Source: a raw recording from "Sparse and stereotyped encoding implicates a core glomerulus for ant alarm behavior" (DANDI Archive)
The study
The authors image odour-evoked calcium signals in the antennal lobe, the brain's first smell centre, of living clonal raider ants (Ooceraea biroi). They ask how alarm pheromones are represented across its glomeruli, and how alike this is between individuals.

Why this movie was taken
It is one of many recordings in which different ants received alarm pheromones, general odorants or paraffin oil (negative control). This worker, 98-104 days into adulthood, received the alarm pheromone 6-methyl-5-hepten-2-one (0.75%) from 2.3 to 7.3 s. Olfactory sensory neurons express GCaMP6s (brighter when calcium rises); their axons end in the glomeruli. Right antennal lobe, two-photon; the record gives up as lateral and right as anterior, but the picture may be rotated or mirrored. Left panel: fluorescence, dim planes brightened. Right panel: rise over the first two volumes, black 0% or less to white +150%; falls are not shown. Each frame is a maximum projection of 8 of 33 planes, 15 µm apart (35-140 µm deep), so depth is lost. 40 volumes, about 1.2 s apart, 0 to 47.18 s; 0.385 µm per pixel, each panel about 148 µm wide. Sideways shifts were cancelled per plane; depth drift and bleaching were not corrected, and movement can cause speckle, patches or bright edges at right.

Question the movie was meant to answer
Does fluorescence in the antennal lobe change around the odour, and if so where, when and for how long?

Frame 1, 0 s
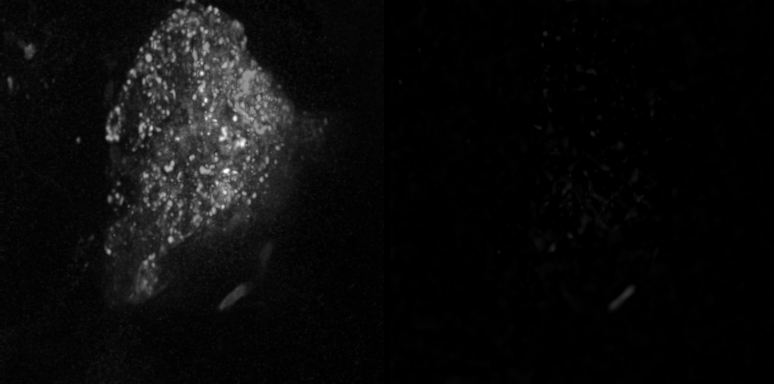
The ant's antennal lobe is at rest, before any odour: this mass of neuropil is where olfactory sensory neurons from one antenna deliver their signals. In insects, neurons expressing the same odorant receptor generally send their axons to the same glomerulus, where they synapse onto projection neurons and local interneurons. An odour is therefore encoded by which glomeruli are driven, and clonal raider ants have about 500 of them. When the receptors open, the neurons fire and calcium enters their terminals, so GCaMP6s here reports the sensory input to the lobe rather than its output.

The indicator's resting fluorescence fills a well-bounded lobe studded with bright puncta, possibly swollen axon terminals or dense indicator deposits. Their brightness probably reflects how much indicator they hold as much as calcium, and projecting the depths together hides most glomerular borders. The rise map is almost empty, with only faint scattered flecks. Because this volume is half of its own baseline, that shows little difference between two volumes, not silent neurons. An elongated structure outside the lobe already differs slightly, perhaps by moving, so it is a poor odour reporter. The pheromone, due at 2.3 s, will test which glomeruli its receptors feed.

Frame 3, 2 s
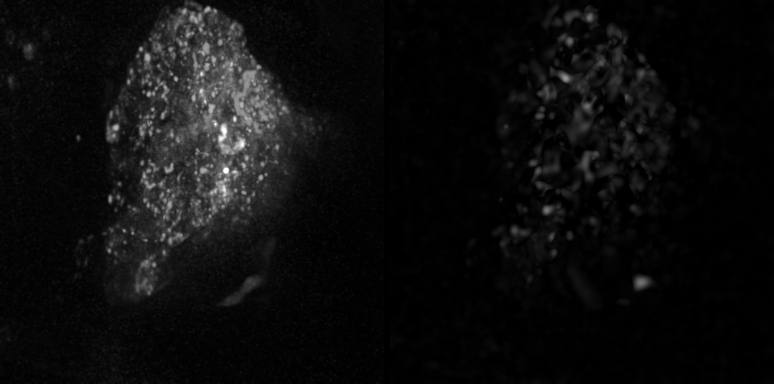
The lobe has probably been shifted by movement of the ant's brain, and this volume does not yet show a clear pheromone response. It falls at about 2.4 s, right at odour onset, and the vapour must still reach the antenna and open receptors before calcium can build up in the axon terminals. The rises appear abruptly but as small, moderate patches scattered through almost the whole lobe, whereas input from a few receptor types should fill discrete glomeruli. Meanwhile many resting puncta fade or change shape, and the elongated structure outside the lobe bends and then partly straightens, supporting the earlier suspicion that it moves. Muscle activity or fluid pulsation could push tissue between imaging planes.

This is also the first volume outside its own baseline, so any displacement shows more strongly. A more diffuse rise near the lobe's centre could be the earliest sensory input, but only persistence or growth in the same place would separate it from movement.

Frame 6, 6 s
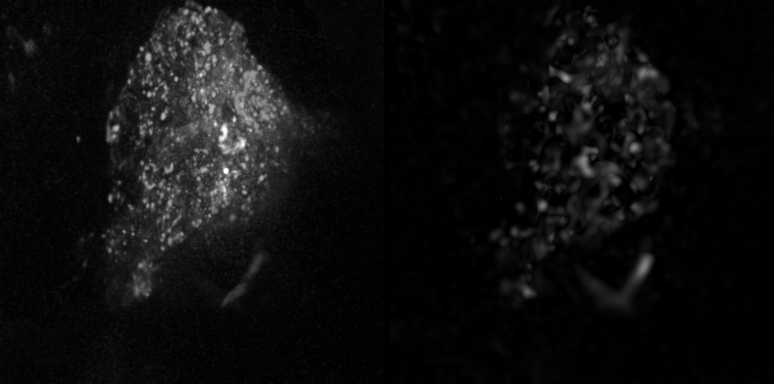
The sensory axons may be receiving weak pheromone input near the lobe's centre, but after almost four seconds of odour there is still no clear response confined to a few glomeruli. A central hooked patch and the diffuse rise beside it hold their places, while the hook brightens and a fainter arch appears next to it only by 6 s. Growing calcium in a few sets of terminals could do this, since GCaMP6s outlasts the spikes that drive it.

Movement remains a strong rival. The elongated structure outside the lobe swings back near its baseline position at about 4 s, then moves away again, most at 6 s, just when the central rise strengthens. The ring-like cluster at the lobe's narrow end also blurs then, suggesting a depth shift. The earlier note trusted persistence too much: a lasting displacement from baseline would also leave fixed patches. Whether the central rise fades after the odour ends at 7.3 s will be more telling.

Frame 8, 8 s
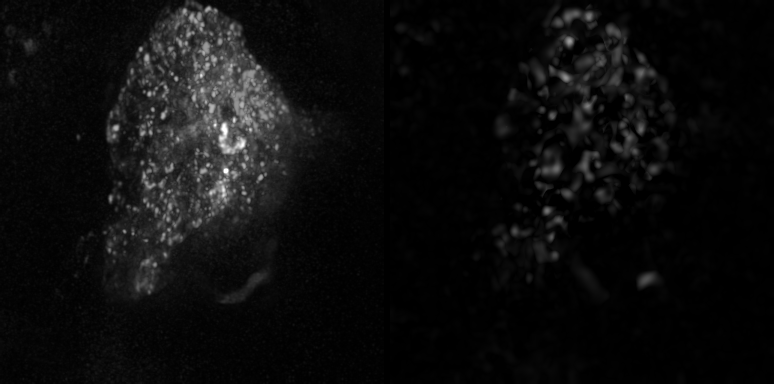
The lobe has probably shifted again, back toward its resting depth in places, but one cluster of terminals is starting to behave differently. The brightest, hook-shaped cluster, probably a single glomerulus, keeps its outline from the odour period yet stands out slightly more from the neuropil around it at 8 s, about a second after the odour ended. Calcium beginning to build in those axons could do this, though the step is still small enough for movement to explain.

The central rises are less promising. While odour was still on at 7 s, the hooked patch, arch and diffuse rise in the lobe's centre barely changed. By 8 s the arch has nearly gone and that patch has dimmed. Falling calcium could contribute, but in the same volume the structure outside the lobe curves back toward its baseline shape and the cluster at the narrow end sharpens into a ring again. New patches also appear toward the lobe's broad end and along one side. Odour offset and movement coincide here, so the arch looks mostly like displacement, and the diffuse rise, which outlasts this shift, is unproven.

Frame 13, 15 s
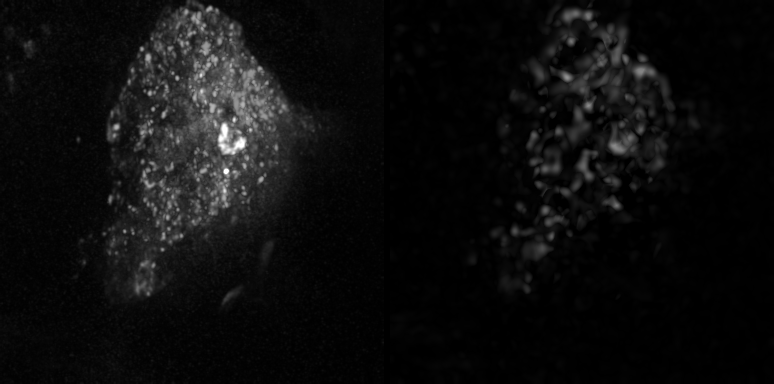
One ring of sensory terminals is probably loading with calcium. The brightest curved cluster, most likely one glomerulus, grows steadily brighter from about 8 to 15 s as its open hook fills into a thicker U. Over these volumes its excess over the neighbouring neuropil rises by almost half, while the rest of the lobe stays level or dims slightly. Depth drift should brighten and dim neighbours too, so it explains a smooth gain confined to one cluster poorly, although it may help reshape the hook. The rise gathers pace only after the odour stopped at 7.3 s. Such a late response is unusual but possible: in fruit flies, some olfactory receptor neuron axons respond at odour offset or keep calcium raised well beyond it (PMC5960692). A spontaneous rise cannot be excluded.

Brief movements continue elsewhere. The arch returns at 10 and 12 s and is gone again by 13 s, while the structure outside the lobe changes shape and then shrinks to two short pieces at 15 s. The diffuse central rise barely changes almost eight seconds after odour offset, although GCaMP6s normally decays within a few seconds, so lasting displacement is the simpler explanation there.

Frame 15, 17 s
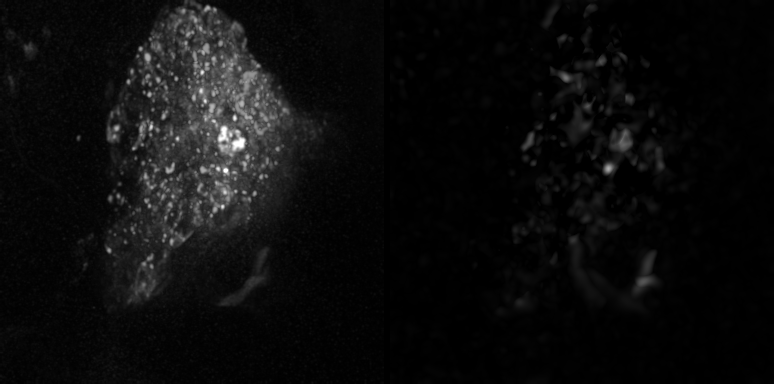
The lobe makes its clearest jump in depth so far, briefly back toward its baseline position, and the jump tests the rise in the brightest cluster of terminals. At 16 s rises are still widespread, with the arch back beside the central hook. One volume later most have gone together, the resting puncta form a different, crisper pattern more like the start, and the ring at the narrow end becomes a slanted streak. Calcium falling in many unrelated axon terminals at once is unlikely; tissue sliding between planes would do this easily. The structure outside the lobe also joins into one curved piece.

The brightest cluster breaks from a U into clumps and loses its strong lower rim of signal, so its outline depends on depth. Most of its brightness stays, however: it still stands out from its surroundings nearly 30% more than before the odour, in a volume that otherwise resembles baseline. This favours a real calcium rise in those axons over displacement. A small patch near the lobe's opposite side, which brightened over the previous few volumes, also outlasts the jump. The diffuse central rise survives more weakly and without decay, so it is not clearly a pheromone response.

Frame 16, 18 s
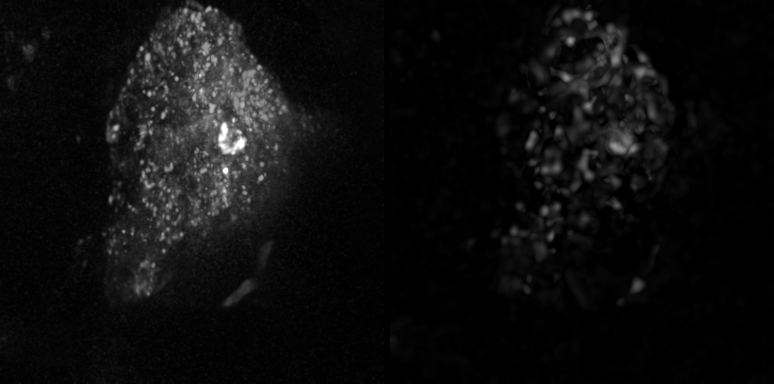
The lobe has slid away from its near-baseline position again after one volume, so the tissue is rocking rather than settling at a new level. Rises again cover nearly the whole lobe as the brightest cluster of terminals re-forms from clumps into an open hook and its lower rim of signal returns. The cluster at the narrow end regains part of its ring, while the structure outside the lobe separates into two pieces. A burst of calcium across so many glomeruli, about 11 s after odour offset, would not explain these matching shape changes; pulsation or muscle pull probably does.

The brightest cluster comes back slightly brighter than before the jump while its neighbours do not, so its slow climb has continued through the movement. That suits calcium accumulating in one group of axons. The diffuse central rise is now fainter and broken among the new patches, so its survival through the last jump counts for less than I suggested. A few other small patches hold their places through both shifts, but without timing tied to the odour they do not identify pheromone-driven axons.

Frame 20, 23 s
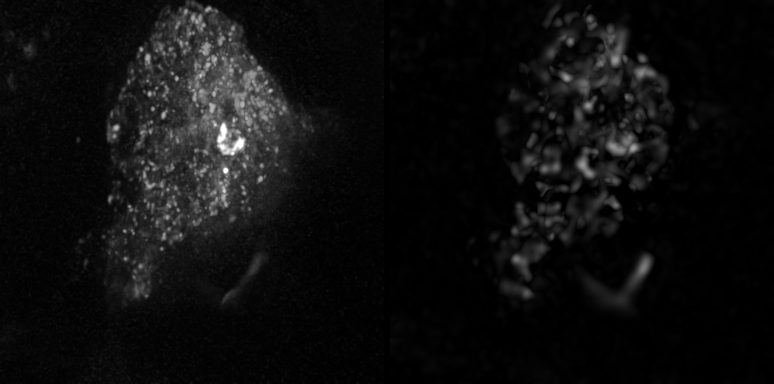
The brightest ring of terminals has probably reached a calcium plateau while the tissue around it keeps rocking. From 19 to 23 s, 12 to 16 s after the odour ended, it keeps its open U and strong lower rim, and its climb levels off at about twice the excess over neighbouring neuropil that it had during the odour. GCaMP6s should have decayed within a few seconds if calcium had fallen, so either the axons keep firing or their calcium clears very slowly. The central hook and many smaller patches also hold their places, but they lack that gradual climb, and a lasting offset in depth suits such a fixed mosaic better.

The structure outside the lobe rises as a V at 19 s, breaks into two faint pieces at 21 and 22 s, then re-forms the V at 23 s as arching patches appear in the nearby lobe. Tissue probably moves back and forth there, perhaps from muscle or fluid pulsation. A patch at the narrow end appears at 21 s and survives that last shift, so movement is uneven. At 23 s a group of terminals near the lobe's opposite side also brightens, possibly another late calcium rise.

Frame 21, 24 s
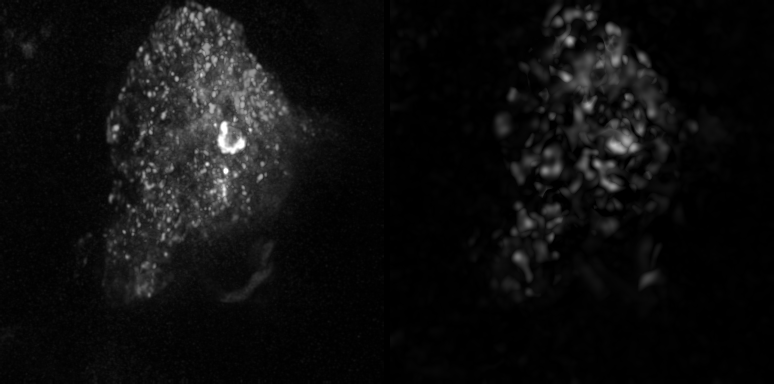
The antennal lobe has probably slid again rather than received new sensory input, because tissue inside and outside it changes shape within one volume, about 17 s after the odour ended. The brightest cluster of terminals joins from a clumpy U into a smoother, fuller hook, and its lower rim of signal strengthens. The central hook dims as a branched patch appears beside it, apparently where the arch came and went earlier. In the same volume the structure outside the lobe bends from a straight bar into a curve, and its V-shaped rise shrinks to a small piece, suggesting it is nearer its baseline position.

That pairing is the reverse of 8 s, when the arch vanished as this structure returned, so I should not have used their timing as evidence that the arch was displacement. Uneven movement still fits best, but intermittent spontaneous calcium in those axons remains possible. At the narrow end, one patch persists while its neighbour fades, again pointing to local shifts.

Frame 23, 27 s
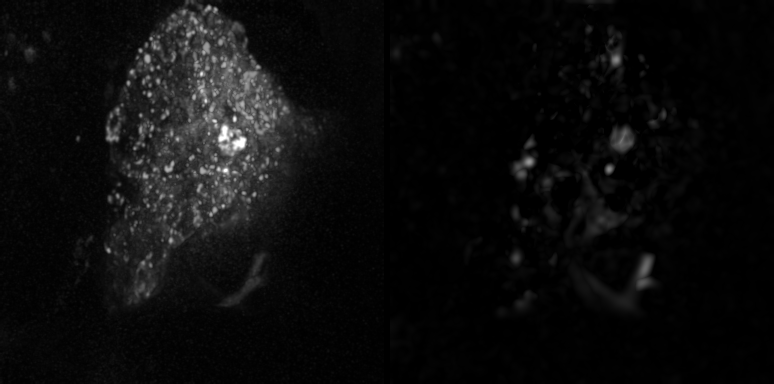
The antennal lobe has probably snapped back close to its baseline position, about 19 s after the odour ended, and one ring of terminals is still clearly brighter than it began. The lobe's pattern of rises is nearly unchanged at 25 s, then almost all of it disappears within one volume. At the same moment the brightest cluster of terminals breaks from a hook into clumps, the resting puncta rearrange and the narrow end becomes a slanted streak, as at 17 s. A near-empty rise map suggests these volumes resemble the baseline ones. This makes most of the long-lasting mosaic, including the central patches, displacement rather than sustained axonal calcium.

The rounded rise over the brightest cluster is the exception. The cluster stands out from its surroundings about a third more than before the odour, locally 60-70% above baseline, so its slow rise was largely real calcium in one glomerulus's sensory axons. It began around odour offset and has lasted, which suits a delayed, sustained response to the pheromone, though one trial cannot exclude spontaneous activity. A pair of patches near the lobe's opposite side also survives, but they brightened later. Outside the lobe, the V strengthens as the lobe realigns, so movement remains uneven.

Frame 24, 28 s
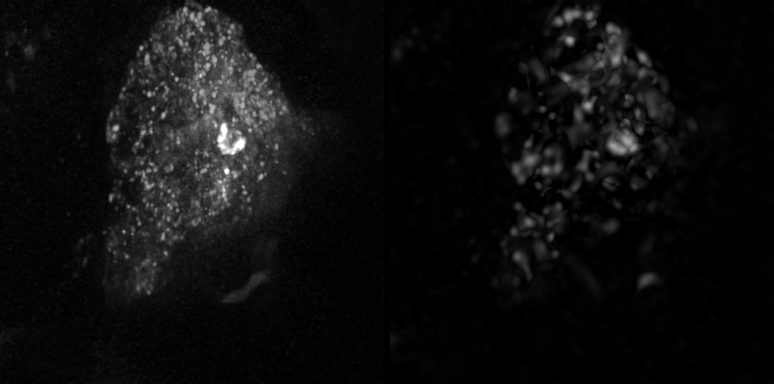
The antennal lobe has probably left its near-baseline position again after about one volume, so its return at 27 s was brief, like the one at 17 s. About 20 s after the odour ended, rises reappear across most of the lobe, while the brightest cluster of terminals re-forms from clumps into an open hook and the streak at the narrow end breaks up. Such widespread rises together with altered shapes suit tissue sliding between planes better than new receptor input. The two brief returns, about 10 s apart, could reflect recurring muscle contraction or fluid pulsation, but two events do not establish a rhythm.

Outside the lobe, the V shrinks to one small piece, again opposite to the lobe's shift. The brightest cluster returns to the plateau it held before the slide, so the movement reshapes its signal without ending it; calcium in those axons evidently stays raised. The pair of patches near the lobe's opposite side and a spot toward the broad end also persist from 27 s, so late or spontaneous calcium remains possible there, though the small spot beside the cluster does not. Only the cluster's rise began close to the odour.

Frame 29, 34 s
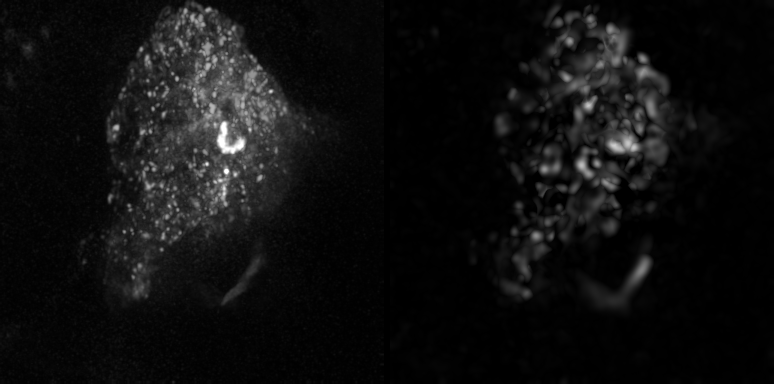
One ring of sensory terminals keeps its calcium plateau while the displaced lobe and surrounding tissue go on rocking, 21 to 27 s after the odour ended. The brightest cluster holds a steady excess over its neighbours through these volumes, which is far longer than GCaMP6s alone would carry a brief burst of spikes. The central hook and many smaller patches also hold their places, but they had vanished at 27 s and returned as much the same pattern, which supports repeated movement rather than calcium rising anew. The pair of patches near the lobe's opposite side fades by about 33 s, so any calcium rise there was transient.

Outside the lobe, the V re-forms by 30 s, shrinks at 31 s and returns at 33 s. A rounded patch near the lobe's adjacent border disappears at 30 s and reappears at 31 s, another sign of uneven local sliding. At 34 s the V is strongest just as the hook and the lobe's side also brighten, and a diffuse patch appears below the hook. Local sliding probably explains these better than late receptor input. The opposite movement seen at 28 s is therefore not a fixed relationship.

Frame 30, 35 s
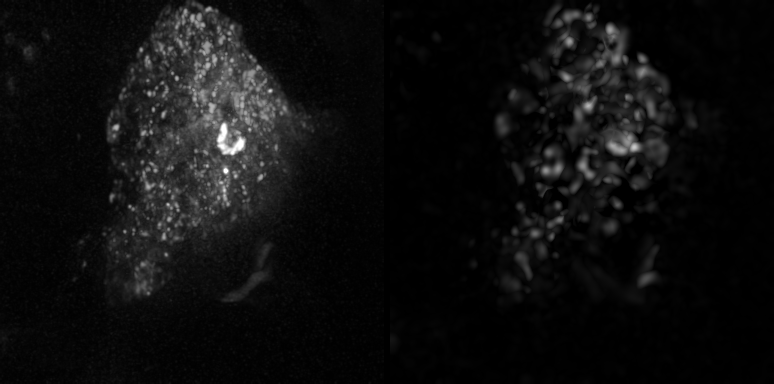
The antennal lobe keeps most of its displaced pattern while the tissue near its lower border shifts again, about 28 s after the odour ended. The diffuse patch below the central hook, new at 34 s, has almost gone one volume later, as has the spot inside the hook. In the same volume the structure outside the lobe kinks into an S-shape and its V-shaped rise breaks into two weak pieces, so local sliding probably produced both changes. A spontaneous calcium rise remains possible for the diffuse patch, but GCaMP6s decays slowly, making such a brief appearance less likely.

The hook dims only modestly, as do the ring of patches beside it and the rounded patch near the border. The brightest cluster's level is unchanged, so its signal does not follow the outside structure. This fits calcium still held high in that one group of axons, while the brief changes around it are mechanical and carry no timing linked to the pheromone.

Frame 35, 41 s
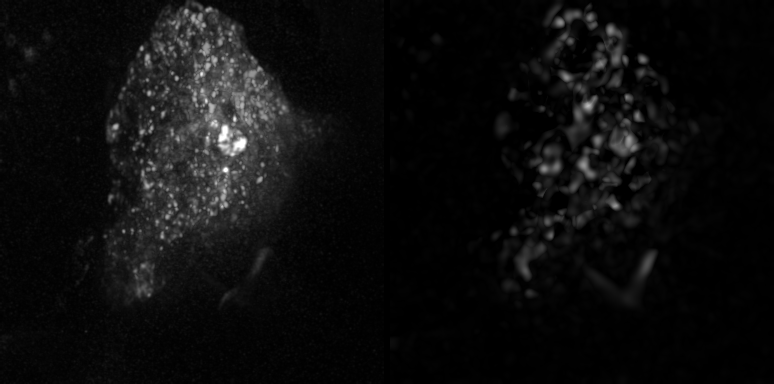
The antennal lobe has probably moved part of the way back toward its baseline position, about 34 s after the odour ended, without ending the raised calcium in its brightest ring of terminals. The pattern of rises stays largely stable through 40 s. Then, within one volume, the brightest cluster changes from an open hook into clumps and loses its strong lower rim of signal, while many patches thin out toward the lobe's broad end and along its side. So abrupt a change of shape suits sliding tissue. The cluster's overall brightness barely falls, so its axons probably still hold the calcium gained after the odour.

Unlike at 27 s, the central hook, the diffuse rise beside it and the two-lobed patch next to the hook survive, and the narrow end keeps its clustered form instead of becoming a streak. The lobe therefore reaches only an intermediate or tilted position. Outside the lobe, the V nearly disappears at 40 s and returns at 41 s, again showing that movement is uneven. No further glomerulus joins the cluster with a rise of its own.

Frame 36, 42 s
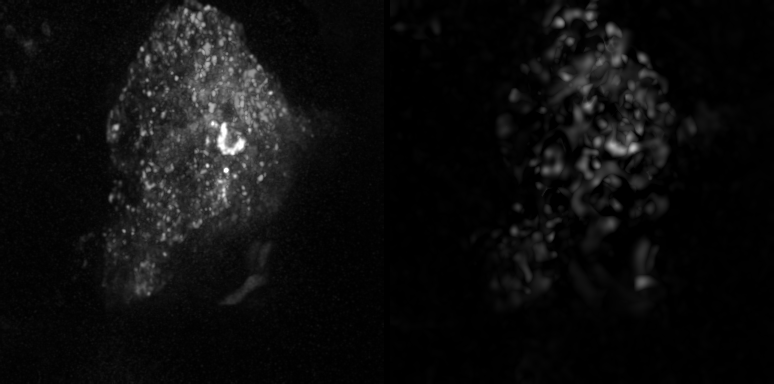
The antennal lobe has probably slid away from its baseline position again, about 35 s after the odour ended. The brightest cluster of terminals re-forms from clumps into an open U, and its strong lower rim of signal returns within one volume. Its overall brightness stays at the same plateau, so the partial return at 41 s was a passing excursion that reshaped the cluster without changing the calcium in its axons.

This is not a simple reversal, however. Smooth, diffuse rises appear toward the broad end and in a branching band below the central hook, and the rounded patch near the lower border returns. Meanwhile the distinct patch at the narrow end breaks up. Outside the lobe, the bar becomes a bright lower piece with two parallel prongs and the V falls apart, perhaps because the tissue moved while successive planes were being scanned. Spontaneous calcium could add to the diffuse band, but its sudden appearance alongside these shape changes favours displacement. The two-lobed patch beside the hook persists, without pheromone-linked timing.

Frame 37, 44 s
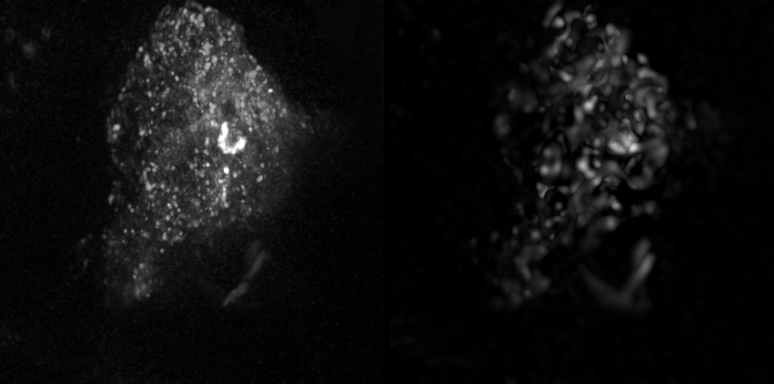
The antennal lobe has settled back into its displaced state, while the tissue outside it slides again, about 36 s after the odour ended. The brightest cluster of terminals keeps its open U, its lower rim of signal and its raised level. The rounded patch near the lower border stays, and the central hook brightens moderately. Outside the lobe, the two prongs and bright lower piece join into one slender bar, and its V-shaped rise re-forms within one volume. The earlier split shape was therefore brief, which fits my guess that the tissue moved during scanning.

The branching band below the hook survives this change, although its outline shifts and small patches sharpen around it. It is therefore not simply part of the outside tissue's brief distortion. A local offset explains it most simply, but slowly decaying spontaneous calcium in those axons would also persist for one volume. Neither this band nor the brighter hook is timed to the pheromone; the cluster's long plateau, which began around odour offset, remains the only change that plausibly is.

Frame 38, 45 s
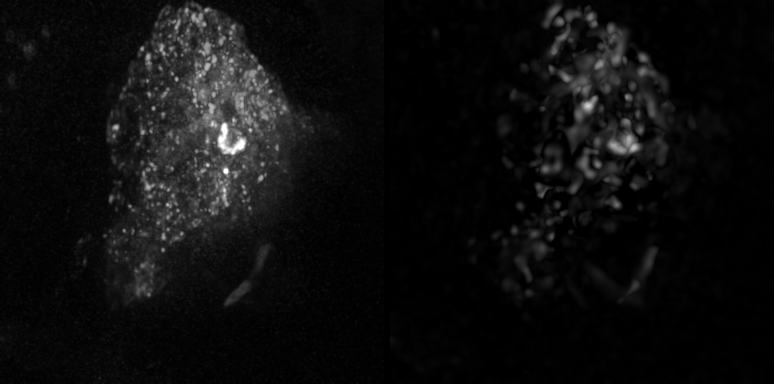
The tissue at the antennal lobe's lower border has probably slid partway back toward its baseline position, about 37 s after the odour ended, while the lobe's centre stays displaced. Within one volume the branching band below the central hook mostly disappears, the rounded patch near the border is lost and the arc beside the brightest cluster of terminals breaks up. Outside the lobe, the bar bends and thickens at its lower end as its V-shaped rise weakens, so a local shift best links these changes. Slow GCaMP6s decay fits so abrupt a loss poorly, though a brief calcium rise could have contributed to the band.

The brightest cluster keeps its open U, its strong lower rim and its brightness, unlike the tissue sliding near it, as expected if calcium is still raised in its axons. The two-lobed patch beside the hook holds. An elongated patch above the hook strengthens modestly, too late and isolated to tie to the pheromone.

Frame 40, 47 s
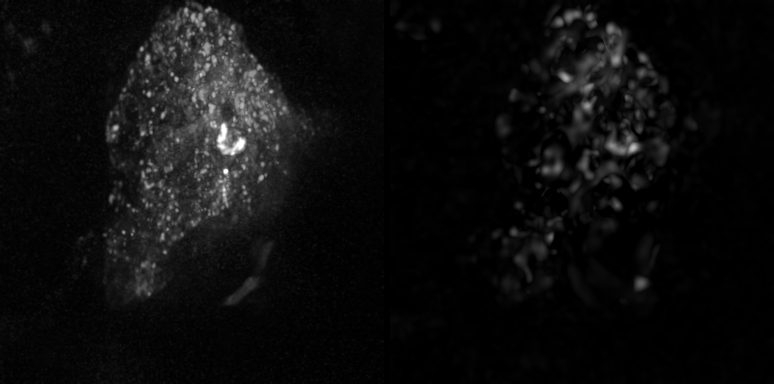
The brightest ring of terminals still holds most of its calcium gain as the recording ends, about 40 s after the odour, while the lobe's lower border slides yet again. By 46 s the branching band below the central hook re-forms and a faint rounded patch returns near the border, just as the structure outside the lobe splits into a lower piece and parallel prongs, much as at 42 s. That repeated pairing makes displacement a better explanation for the band than spontaneous calcium. By 47 s the central hook and the upper part of the cluster's rise have weakened on the map, while the cluster's lower rim and the two-lobed patch beside the hook hold. Faint tissue well beyond the lobe now also rises, so not all change follows the sensory axons.

Over the whole recording, one probable glomerulus shows a rise that movement does not explain: it starts around odour offset, climbs for about ten seconds and then stays raised. No glomerulus shows a clear rise during the odour followed by decay. Weak or brief receptor input could be hidden by movement.

